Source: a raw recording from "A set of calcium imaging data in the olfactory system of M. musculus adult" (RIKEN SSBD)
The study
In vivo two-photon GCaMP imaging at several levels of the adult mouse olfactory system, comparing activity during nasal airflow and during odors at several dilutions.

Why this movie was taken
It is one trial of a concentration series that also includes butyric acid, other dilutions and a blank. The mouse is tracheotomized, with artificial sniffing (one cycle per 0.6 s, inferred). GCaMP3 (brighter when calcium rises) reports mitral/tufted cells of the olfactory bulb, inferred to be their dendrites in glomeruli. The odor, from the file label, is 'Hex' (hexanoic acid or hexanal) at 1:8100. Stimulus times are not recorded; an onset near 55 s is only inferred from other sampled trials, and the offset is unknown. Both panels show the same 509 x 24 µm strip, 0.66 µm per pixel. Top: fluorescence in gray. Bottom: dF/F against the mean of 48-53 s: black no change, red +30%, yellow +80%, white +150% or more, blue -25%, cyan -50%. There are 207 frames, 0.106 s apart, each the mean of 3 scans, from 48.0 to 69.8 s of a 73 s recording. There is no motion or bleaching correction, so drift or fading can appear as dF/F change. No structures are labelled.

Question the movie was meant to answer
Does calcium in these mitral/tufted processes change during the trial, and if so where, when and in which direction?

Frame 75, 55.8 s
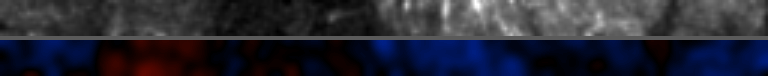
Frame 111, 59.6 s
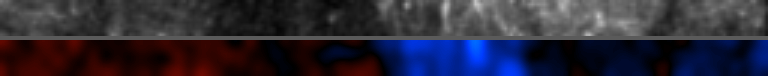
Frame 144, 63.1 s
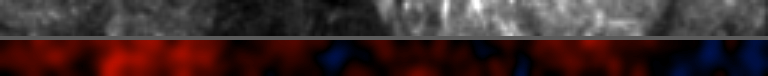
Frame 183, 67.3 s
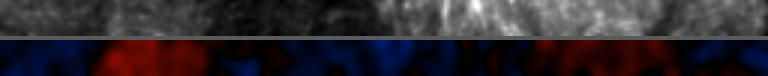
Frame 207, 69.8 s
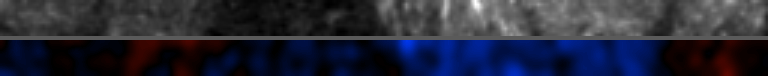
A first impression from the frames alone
The sniff rhythm in the tufts becomes larger than before the odor while suppression lifts. Seen: peaks near 61.9, 62.5 and 63.1 s approach or pass baseline, yet sampled troughs at 61.7, 62.3 and 62.9 s remain clearly suppressed. This swing looks larger than the roughly 7% pre-odor rhythm and contrasts with the halved rhythm during deep suppression. Inference: sensory drive may return while inhibition still arrives at one phase of the sniff, so the tufts are gated on and off each cycle. Release would then be a change in phase-specific gain as well as a return of the mean.

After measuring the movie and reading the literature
Sniff rhythm returns to normal, not above
When one odor-silenced glomerulus of the mouse olfactory bulb recovers, its sniff-by-sniff calcium rhythm, which had roughly halved, climbs back to about its pre-odor size and does not overshoot it.

Air moving through the nose makes mitral and tufted cells pulse with every sniff, even without odor. In this trial one glomerulus with bright streaks is suppressed by 'Hex' at 1:8100. The first reader thought that, as suppression lifted, the sniff rhythm became larger than before the odor, and suggested inhibition gating these cells at one phase of each sniff. That mechanism cannot be tested here: there is no airflow trace, no image of inhibitory cells and no repeat of the trial.

The peaks and troughs are real. At full frame rate the peaks at 61.9, 62.5 and 63.1 s lie at -3, -5 and +5%, and the troughs between them at about -23 and -20%. But the comparison with the earlier rhythm is wrong. Before the odor the peak-to-trough size averages 22.6%, not about 7%. It falls to 9.8% during deep suppression and returns to 18.2% at release and 21.2% just after. None of the 3 release cycles (20 to 22%) exceeds the earlier range (17 to 27%). Different windows, detrending, sub-regions, the color panel, removal of neighboring light and division by the local mean agree for the release window. Enlarging the release rhythm by half returned 27.6%, so a clear excess would have been seen. Sideways motion predicts almost no rhythm; focus motion cannot be checked. Frame averaging affects every window alike.

Some values lean the other way. Just after release one small sub-region is slightly above its baseline (21.7 v 21.0%), and one cycle reaches 25.0%, within the earlier range.

The first reader probably met a strobe effect: most stills were about 0.63 s apart, and a sniff lasts 0.60 s. This is inference.

Release therefore looks simpler than proposed. The mean is about 10% low while the rhythm is near its usual size, so peaks and troughs are both shifted down. The phase hardly moves (133, 141, then 144 deg late).

Of four other movies, only 'Hex' 1:900 can test this. It repeats the halving (17.9 to 7.9%) and a partial recovery (11.4, then 14.0%), without overshoot, though its pre-odor rhythm was already falling. The blank stays at 19 to 24%. Butyric acid excites this glomerulus.

The nearest paper opened links most suppressive calcium signals in these cells to reduced glutamate input; another finds odor inhibition permitted throughout the breathing cycle. The source paper could not be found. The rhythm might recover slightly before the mean, but three overlapping cycles cannot show it. The claimed excess is not real.

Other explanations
1. Sniff-phase gating by inhibition, giving an enlarged swing (about 3%). For: troughs remain low while peaks recover. Against: 0 of 3 release cycles above the earlier range, no release-specific phase shift, and a x1.5 or x2 excess would have been seen. Inhibition itself was not imaged, so gating without any enlargement is untested.
2. Rhythm recovers ahead of the mean (about 12%). For: at comparable cycle means, release cycles are 18-23% v 11-22% on entry and 12-22% late. Against: ranges overlap, n = 3; Hex 1:900 release 10-17% v 6-14% on entry, with imperfectly matched means.
3. Out-of-focus light from the neighbor at x 545-650, whose own rhythm grows (14.8 to 24.9%) (minor contributor at most). Against: subtracting 10-30% of it moves the release value only from 18.2 to 17.0-17.8%.
4. Motion, focus or fading (about 3%). For: slow late decline; no correction applied. Against: lateral shifts predict at most 0.03% rhythm; neighboring glomeruli change in opposite directions with sharp borders. Focus shift not measurable.
5. Separately, an illusion from stills sampled near the sniff period explains the first reading (about 80%, inference).

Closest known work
Nearest opened: PMC8059884, glutamate and calcium imaging in mitral/tufted glomeruli; suppressive calcium responses are nearly always accompanied by reduced glutamate, with little evidence for lateral inhibition; respiratory coupling varies by odor. Same: odor suppression and inhalation-linked signals. Differs: the passages read do not measure rhythm size at release. PMC5179112 (opened): respiration gates sensory-evoked firing, while odor-evoked inhibition appears permitted throughout the cycle; optogenetic input, spikes. PMC6597857 (opened): artificial inhalation and two-photon imaging; inhalation-linked suppression is seen but rare and its detection depends on baseline activity; no release analysis in the passages read. PMC6397952 (opened): no match for Iwata; abstract on concentration change. PMC5719977, PMC3610170: abstracts only. Left as new: nothing, since the excess is absent.

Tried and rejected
Rejected: amplitude excess in the release window in any sub-region, window, detrending order, color panel, gray scale, or after dividing by local mean; release-specific phase shift; neighbor bleed; lateral motion. Not settled: rhythm recovering before the mean. Side finding, not pursued: the neighbor at x 545-650 reaches a rhythm of 28.9% near 62 s v a maximum of 21.1% before odor and 21.8% in the blank; Hex 1:900 reaches 23.8%. It accompanies a mean increase and looks like an ordinary offset response. Not possible: airflow phase, focus motion, interneuron activity.

